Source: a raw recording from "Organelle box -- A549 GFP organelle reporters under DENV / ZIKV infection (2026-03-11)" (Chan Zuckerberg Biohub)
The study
Live A549 human lung adenocarcinoma cells, each well carrying one GFP-tagged organelle marker, were imaged every 6 h on a spinning-disk confocal in two uninfected wells, one Dengue virus well and one Zika virus well per marker.

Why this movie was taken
It is one of 9 fields from the Zika virus well (D6) for the GOLGA2 marker, part of a systematic collection comparing organelles with and without infection; it was not chosen for what it shows. Two grey panels show the same field. Left: GFP-tagged GOLGA2, a Golgi apparatus marker, as a maximum projection that may not span the whole cell depth (reduced in size, gamma 0.7, fixed contrast; brightest parts can saturate). Right: label-free phase, one plane, reconstructed from brightfield. Scale 0.353 µm per pixel. Four frames, at 0, 6, 12 and 18 h after the first frame; filming began a few hours after virus was added, exact delay and dose not given. No channel reports which cells are infected. Cells can move, divide or detach unseen between frames. No correction for bleaching, drift or focus was added.

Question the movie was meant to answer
In a well given Zika virus, do the GOLGA2 signal and the appearance of the cells change over 18 h, and if so how, compared with uninfected wells?

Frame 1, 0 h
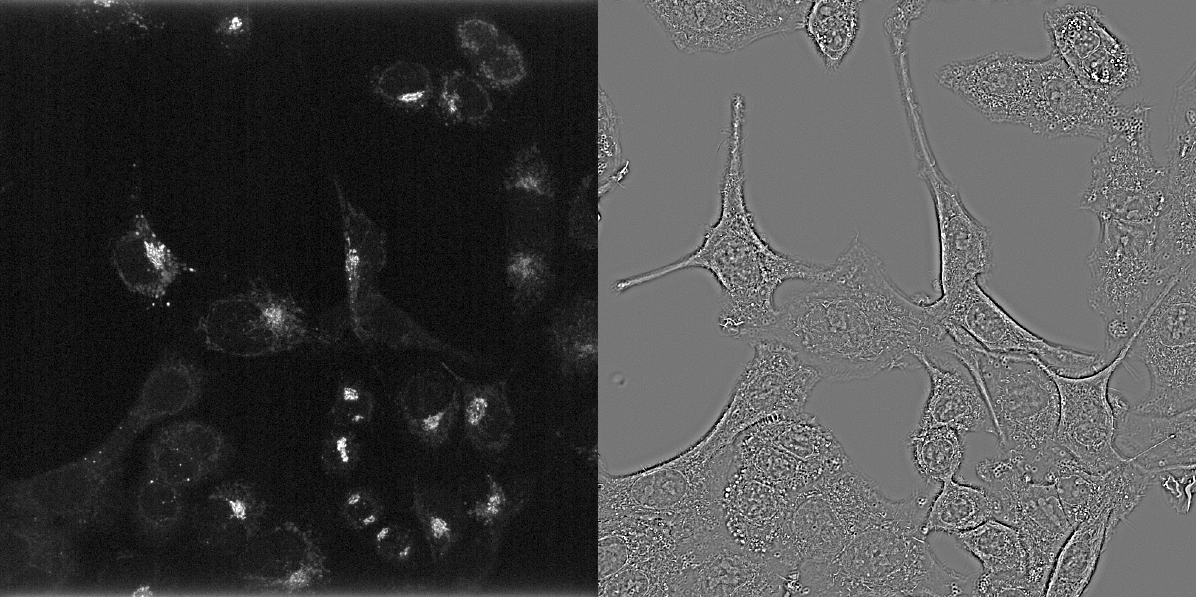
These A549 lung epithelial cells are still sorting their secretory traffic through largely intact Golgi complexes. GOLGA2 (GM130) is a matrix protein of the cis-Golgi, the face that receives cargo from the ER. In interphase, dynein normally gathers Golgi stacks along microtubules toward the centrosome, where they link into a ribbon beside the nucleus. Zika depends on this route: it replicates and buds at ER membranes, then its particles pass through the Golgi, where glycans are processed and furin cleaves prM. The experiment asks whether that load changes Golgi organisation or cell health.

Most labelled cells hold a compact juxtanuclear cluster, but the baseline is already varied. Several small cells in the lower cluster carry two separate Golgi bodies on opposite sides of the nucleus, probably because they divided recently and have not yet rejoined their ribbon; RPE1 cells also form two compact Golgi just before mitosis (PMC7290758). Uninfected wells contain such cells too. One branched cell has puncta scattered around its main cluster, a broad, spread cell has GOLGA2 fraying outward from its centre, and a few cells show mainly dim, diffuse signal, as in every uninfected field checked, so tag expression is probably uneven.

The cells are attached and spread, some with long processes, without widespread rounding. A few already hold small vesicles, clustered beside the nuclei of the compact upper-right pair and lining the margin of the lower-left group. Uninfected cells show similar vesicles, so none of this variation can be assigned to Zika.

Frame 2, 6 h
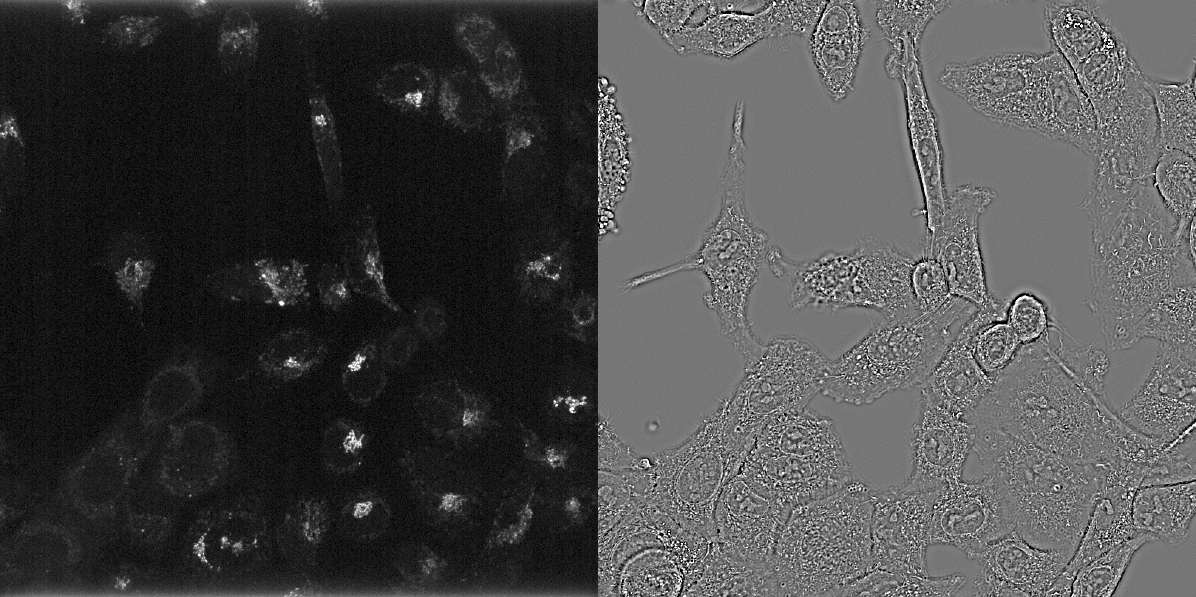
The small lower cells have probably rebuilt single Golgi ribbons. Where pairs of GOLGA2 bodies flanked the nucleus, similarly placed, larger cells now mostly hold one compact, reticular cluster. This favours the earlier post-mitotic explanation, although a 6 h gap prevents certain tracking. Division continues: two small, rounded, touching cells with faint GOLGA2 now sit where a dim, elongated cell lay, and are probably its daughters.

Golgi order loosens elsewhere. One central cell spreads GOLGA2 through a broad patch of fragments and bright blobs, next to a mass of coarse, vacuole-like granules about 20 by 15 µm. At the lower edge of the group, a large flat cell has its Golgi split into a crescent and several chunks around the nucleus; cells in S or G2 can spread their Golgi this way (PMC7290758). A cell at the left edge has a margin studded with round vesicles but a clear nucleus. Zika can vacuolate cells and disturb Golgi traffic, so infection is a candidate, but stress, cell-cycle stage or normal remodelling could do the same. The branched cell stays attached, yet the brightest part of its Golgi has lost about two thirds of its signal and most peripheral puncta are gone.

The persistently dim cells at lower left remain spread, which favours low tag expression over progressive Golgi loss. There is no field-wide Golgi collapse.

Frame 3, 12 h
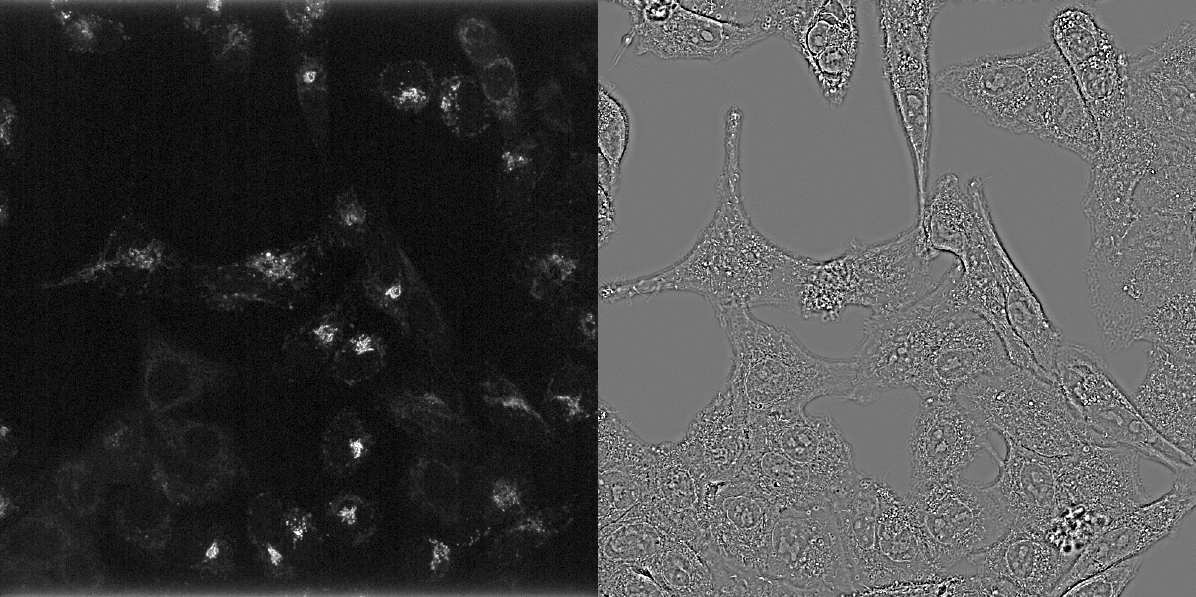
Golgi ribbons are now loosening in several cells, while coarse vesicles appear in a new place. The central cell keeps its fragmented, blobby GOLGA2 beside a dense vesicle mass of much the same size as before, so this state has lasted at least 6 h. In one of the upper-right cells, GOLGA2 forms separate beads along the nucleus, and a lower cell holds a spray of round blobs. At lower right, a new cluster of large vesicles sits between a loose, grainy GOLGA2 patch and a trail of puncta, with little GOLGA2 of its own. Swollen ER or endolysosomes are possible, and Zika can cause such vacuolation, but with infection unmarked, stress or a dying cell lying on its neighbours fits too. A bright, rounded body at the top edge may be another dying cell.

The branched cell has redistributed its Golgi rather than regained it: the central cluster is no brighter, but GOLGA2 is now strung along its process, probably on microtubules. The rounded pair is gone; spread, elongated cells occupy that region, probably including the daughters. Many neighbours still hold compact juxtanuclear Golgi, arguing against well-wide failure.

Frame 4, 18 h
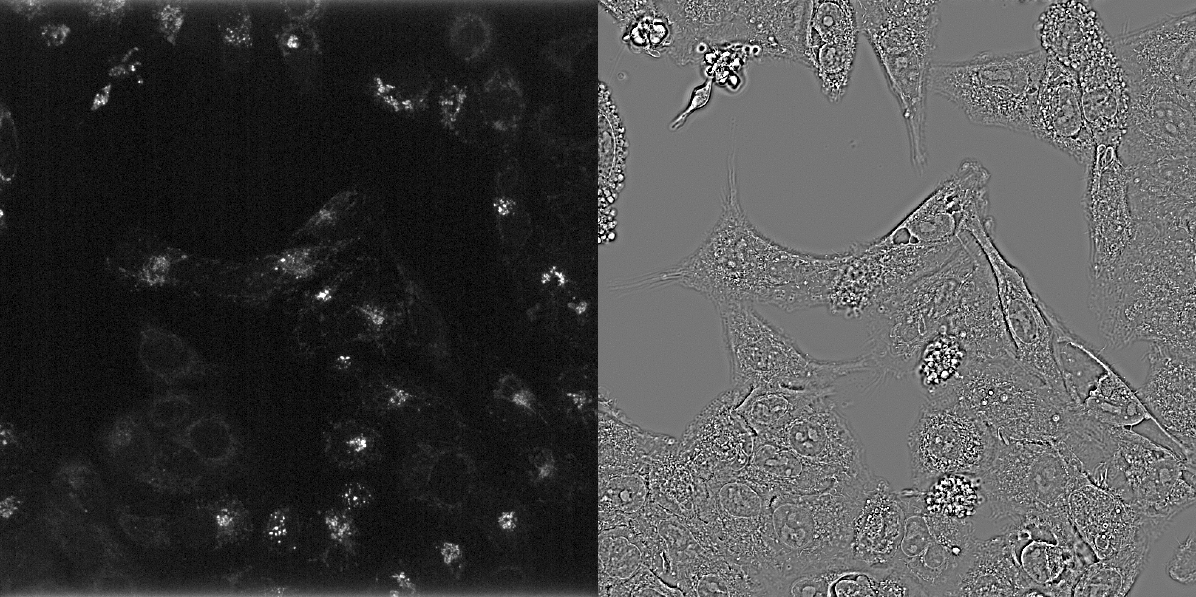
Golgi disorder and cell damage now extend further than at 12 h. GOLGA2 ribbons have given way to separate round blobs in a number of lower and upper-right cells, as if stacks had lost their links. In this field the largest piece holds on average about 73% of a bright Golgi's area, against about 86% at the start. In four uninfected fields filmed alongside, the share at this time is 92 to 98%, so late fragmentation is not simply what culture and imaging do.

In the lower cluster, two compact bodies, roughly 15 to 20 µm across and packed with vesicles, each hold only scattered GOLGA2 dots. Vacuolated or dying cells fit best. Dividing cells also scatter their Golgi, and a blebbed pair in an uninfected well had the same dots, but these bodies lie 40 µm apart and show no clear nucleus. The vesicle cluster seen at lower right is gone from its place; it may have moved, dispersed or detached. The compact upper-right cells now have margins studded with vesicles.

At the top, two bright, shrunken, blebbed cells are probably dying, one with bright GOLGA2 clumps. Caspases cut Golgi-linking proteins during apoptosis, so fragmentation could follow death signalling rather than viral traffic directly. Advancing Zika infection is a reasonable candidate for the spread, but no infected cell is marked.

Many cells stay spread with juxtanuclear Golgi. The central vacuolated cell persists, and the branched cell's GOLGA2-lined process has thinned to fine strands without GOLGA2.

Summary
GOLGA2 marks the cis-Golgi, which receives ER cargo and which Zika particles cross as they mature. In interphase, microtubules and dynein normally gather linked Golgi stacks beside the nucleus. At 0 h, most labelled A549 cells held such clusters, though some were already loose, a few cells held small vesicles, and several small cells carried two Golgi bodies. By 6 h, similarly placed larger cells mostly held one, consistent with Golgi reassembly after division. A rounded pair at 6 h suggests that division continued. From 6 h, a central cell kept fragmented GOLGA2 beside a packed mass of coarse vesicles, and a left-edge cell was rimmed with vesicles. At 12 h a vesicle cluster appeared at lower right, and Golgi beading showed in several cells. By 18 h, more cells had blob-like Golgi, two compact bodies were packed with vesicles and held only scattered GOLGA2 dots, and two blebbed cells were probably dying. Many cells stayed spread with juxtanuclear Golgi, so damage was patchy while the population as a whole kept its organisation.

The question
This movie answers partly. Golgi form changed more than Golgi signal. The largest piece held about 86% of a bright Golgi's area at 0 h and 73% at 18 h; a second field of the same well went from 95% to 74%. Four uninfected fields in two wells went the other way, from 81–92% to 92–98%, while total GOLGA2 signal stayed within a few per cent here. The gap narrows if fainter Golgi are counted, and fields of one well are not independent. Vesicle-packed or blebbed cells also increased, and the second Zika field gained them too. Uninfected fields showed small vesicles, scattered Golgi and dim cells, but the one clear blebbed pair there was replaced by two cells with compact Golgi, so it was probably dividing. Late fragmentation and damage are therefore associated with the Zika well. Whether the virus acts directly in these cells is not answered, because infection is unmarked and only one Zika well was filmed. Elsewhere, dispersed GM130 was reported at 48 h in infected Vero and BHK cells (PMC8648732), and wild-type A549 cells kept their confluency for 6 days after a low Zika dose (PMC7349056), so death this early would be unexpected at a low dose; the dose here is unknown.

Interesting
1. The central cell apparently kept a vesicle mass about 20 µm across beside disordered Golgi from 6 to 18 h without detaching. This could be a tolerated, virus-induced vacuole state or swollen endolysosomes. The association is fairly sure, the cause unsure, and the mass could belong to a neighbour. Test by staining for Zika envelope or NS3 with ER and LAMP1 markers, with faster imaging to learn which comes first.

2. The branched cell's Golgi lost about two thirds of its peak signal by 6 h and did not regain it; GOLGA2 lined a process at 12 h and had left it by 18 h. Golgi elements may follow microtubules during shape change, so dispersal need not mean damage. Moderately sure of the pattern; 6 h gaps hide the route, and focus could contribute to the dimming. Test with labelled microtubules, minute-scale imaging and dynein inhibition in uninfected cells.

3. Several lower-left cells showed dim, diffuse GOLGA2 outlining the nucleus throughout, without a bright cluster, yet stayed spread. Similar cells occur in every uninfected field checked, so Zika is not needed to explain them. They may express little tag, or hold GOLGA2 off Golgi membranes. The pattern is clear, its meaning unsure. Test by co-staining total GM130 and a second Golgi protein such as giantin.

